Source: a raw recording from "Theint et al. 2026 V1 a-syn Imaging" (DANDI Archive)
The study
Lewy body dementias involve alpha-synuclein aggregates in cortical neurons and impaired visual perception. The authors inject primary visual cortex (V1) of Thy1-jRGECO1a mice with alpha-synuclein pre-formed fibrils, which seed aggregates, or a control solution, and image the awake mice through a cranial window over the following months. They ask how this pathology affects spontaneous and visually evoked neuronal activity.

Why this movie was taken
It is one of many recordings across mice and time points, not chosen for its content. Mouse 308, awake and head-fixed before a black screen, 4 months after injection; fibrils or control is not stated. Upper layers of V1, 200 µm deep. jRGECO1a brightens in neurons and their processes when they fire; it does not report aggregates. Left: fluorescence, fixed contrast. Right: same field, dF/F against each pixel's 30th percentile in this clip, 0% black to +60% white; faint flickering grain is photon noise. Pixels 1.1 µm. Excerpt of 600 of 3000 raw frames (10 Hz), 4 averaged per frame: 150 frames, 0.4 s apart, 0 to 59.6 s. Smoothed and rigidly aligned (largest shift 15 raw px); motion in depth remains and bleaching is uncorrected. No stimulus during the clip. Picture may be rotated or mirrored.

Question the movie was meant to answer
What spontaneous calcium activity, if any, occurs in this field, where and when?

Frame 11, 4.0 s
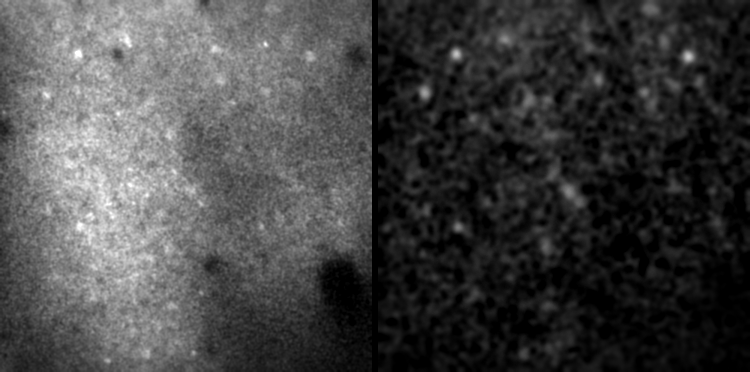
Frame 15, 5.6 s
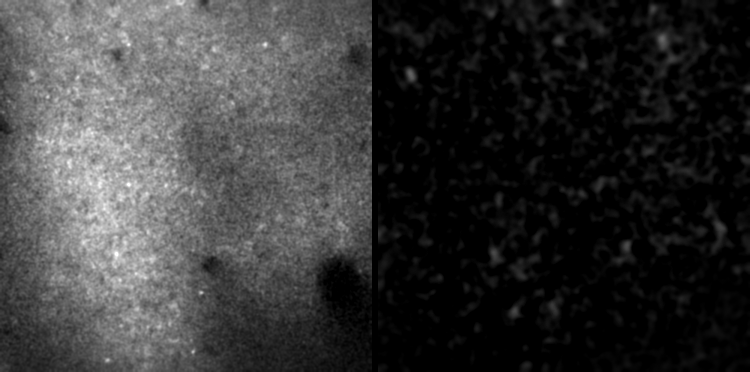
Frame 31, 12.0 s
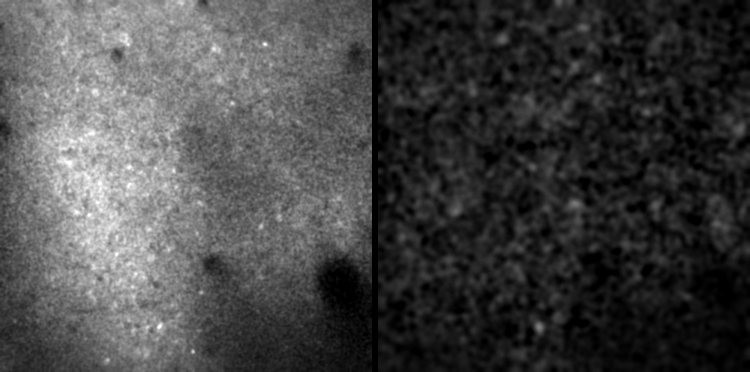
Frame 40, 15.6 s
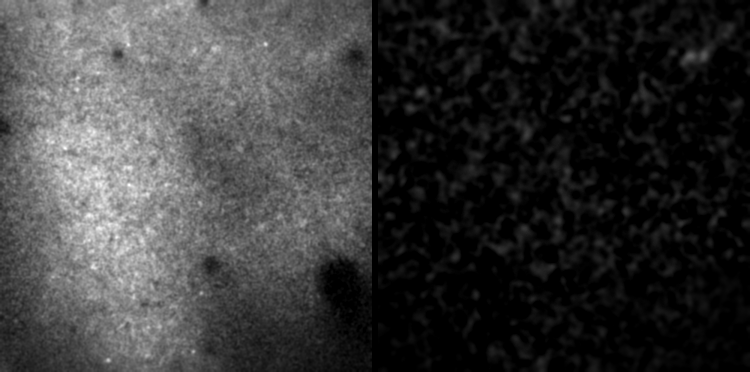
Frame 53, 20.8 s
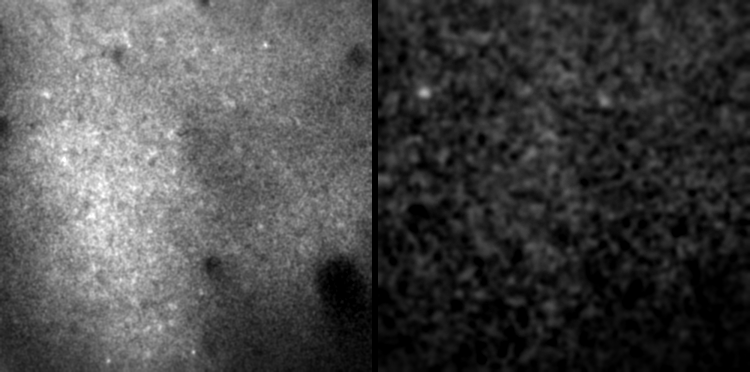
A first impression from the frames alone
The active member of two adjacent cell pairs changes across the first raised state. Seen: the neuron bursting at 3.6, 13.6 to 14.8 and about 17 s lies roughly one soma width from the cell that turns on at 23.6 s. Near the lower edge, the neuron active at 10.0 and 20.0 to 20.4 s likewise lies roughly one soma width from the neuron that fires from 23.6 to 34 s. The offsets differ in direction between the pairs while the vessels and fixed puncta stay in place, so a common sideways shift does not explain both. The earlier lower-edge cell returns at 56.8 s. Inference: the episode may have switched the local active ensemble, perhaps through lateral inhibition or a change of arousal. Alternatively, the plane may have settled a few micrometres away, revealing a neighbour that lies slightly deeper or shallower.

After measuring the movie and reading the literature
Neighbouring neurons take turns, probably by chance
In two places in a mouse's visual cortex, one neuron was active before a brief jolt in the image and its close neighbour brightened after it, but two such handovers are close to what independent, sparsely firing cells would give, and the jolt also left the image itself slightly changed.

The tests that the switching claim needs are mutual exclusion beyond chance, a stable plane, and repetition in the same cells. The first is not met clearly, the second came out against it, and the third cannot be run: the cells are in no other supplied movie and the remaining raw frames are not available.

What is seen: two pairs of adjacent somata, about 15 and 13 µm apart, with non-overlapping footprints. A1 fires at 3.6, 13.6-14.8 and about 17 s; B1 at 7.6-12.0 and about 20 s. B2 fires from 23.6 to 34.0 s, up to +77%, and B1 returns at 55.2-57.2 s. So 1 of 2 pairs is a clean exchange of transients. In the other, A2 mainly steps up, and it was already raised at 0-0.4 s. All four cells remain visible before and after, so neither pair is one displaced cell.

Mutual exclusion is ordinary. Circular shifts give no overlap in 15-18% of cases; 77 of 135 adjacent active pairs across the movies never overlap, against 61% of distant pairs in this one. The strict field count is 3 of 16 adjacent pairs switching, 1.75 expected, P 0.26. Against my reading, a looser count gives 5-6 of 16, P 0.04-0.12, with P 0.02 at one boundary, and pair A is negatively correlated within each epoch as well. B2's firing does not explain B1's silence, which began first and outlasted it by about 20 s.

The image itself changed. With active cells masked, its pattern steps at about 23.6 s and partly back at about 50 s, the largest change at any boundary tested in six movies. Regressing it out shrinks the pair correlations to -0.17 and -0.02, though that may over-correct. A1 and B1 also become slightly fainter and B2's resting level rises. Focus or deformation may therefore explain much of A2's step. It does not explain B2, whose transients end while the shifted pattern persists. Axial shift, deformation and neuropil change were not separated.

Frame averaging cannot make changes of ten seconds or more, but a 60 s excerpt with one raised state of this size makes chance splits look like switches.

Opposite brightness changes from axial motion in awake V1 are published (PMC7318612), as are spontaneous ensembles of changing membership (PMC8376248). The source paper was not readable. I judge this ordinary sparse firing (about 70%) with an image change contributing. That the animal moved, and any role for inhibition or arousal, are untested.

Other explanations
1. Plane or tissue change as the main cause (about 20%; a contribution to A2 is likely). For: with active cells and both pairs masked, the image pattern steps at about 23.6 s and partly back at about 50 s, in the left half, right half and darkest pixels. The corrected pattern correlation across the episode is 0.96, the lowest of all boundaries tested in six movies. A2 follows it (r 0.68), and B2 does too (r 0.60). A1 and B1 become slightly fainter, B2's resting level rises and falls back. Against: all four cells stay visible, and B2's +77% transients fall back by about 35 s while the pattern stays shifted until about 50 s. Not separated: axial shift, non-rigid deformation, lasting neuropil change. No z-stack exists to measure depth.

2. The episode switched the local ensemble through inhibition or arousal (about 7%). For: 0 of 150 frames have both members on; the borderline excess of opposite neighbours; A's negative within-epoch correlation. Against: the chance tests; B1 was silent from about 21 s, before B2's main burst, and stayed silent for about 20 s after B2 stopped, so B2's firing does not account for it. Inhibition and arousal cannot be tested here.

3. One displaced cell per pair: rejected (<2%). Two cells are visible at once and pre-to-post vectors share no direction (resultant 0.27).

4. Display, averaging or baseline artefact: unlikely (<2%). The transients are in the left fluorescence panel, and averaging four frames cannot create a change lasting 10 s or more. Choosing this excerpt does matter: with only one raised state of this size in 60 s, a chance split looks like a switch.

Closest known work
Nearest opened: PMC7318612 (Ryan et al. 2020). In awake mouse V1 during running, the plane moves several µm in depth, and the text for Figure 2 describes one ROI dimming while another brightens. Same: opposite-sign changes tied to movement. Differs: synaptic boutons, and the paper says larger structures change less; here B2 has real transients. What is left as new: nothing established, only two adjacent soma pairs in one clip.

PMC8376248 (opened; Pérez-Ortega et al. 2021): spontaneous V1 layer 2/3 ensembles, some stable and some transient, tested against circular shifts. Same: membership changes. Differs: days and population scale.

PMC5030095 (opened; Pakan et al. 2016): in darkness excitatory V1 neurons are largely unresponsive to locomotion; SST responses vary. Differs: no adjacent pairs in the passages read.

PMC5911487 (opened): stimulating one V1 neuron significantly activates <0.75% of layer 2/3 cells within about 200 µm. Differs: driven firing.

PMC10774145 (not opened, abstract only): optogenetic V1 ensembles suppress all cells beyond 30 µm and activate closer, similarly tuned cells. Differs: driven ensembles.

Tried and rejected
- Disc traces for A2: its sustained step inflates the noise estimate, so no event passes; demixed traces and resting contrast used.
- Whole-image epoch correlations (0.92-0.95) were confounded by active cells; these were then masked.
- Brightness of the 60 brightest unmasked puncta: spread of t 1.50 across the episode, 0.99 and 1.16 within epochs; only weak support for a plane change.
- Same cells in the same mouse's other movies: fields do not match.
- Common direction of pre-to-post vectors: none in main or 104 (0.27, 0.32); 0.87 in 892, but 3 pairs.
- The strict switch test missed pair B; a graded index recovered it and raised the count.
- B1's resting level at 54-60 s could not be measured, as no event-free frames remained.

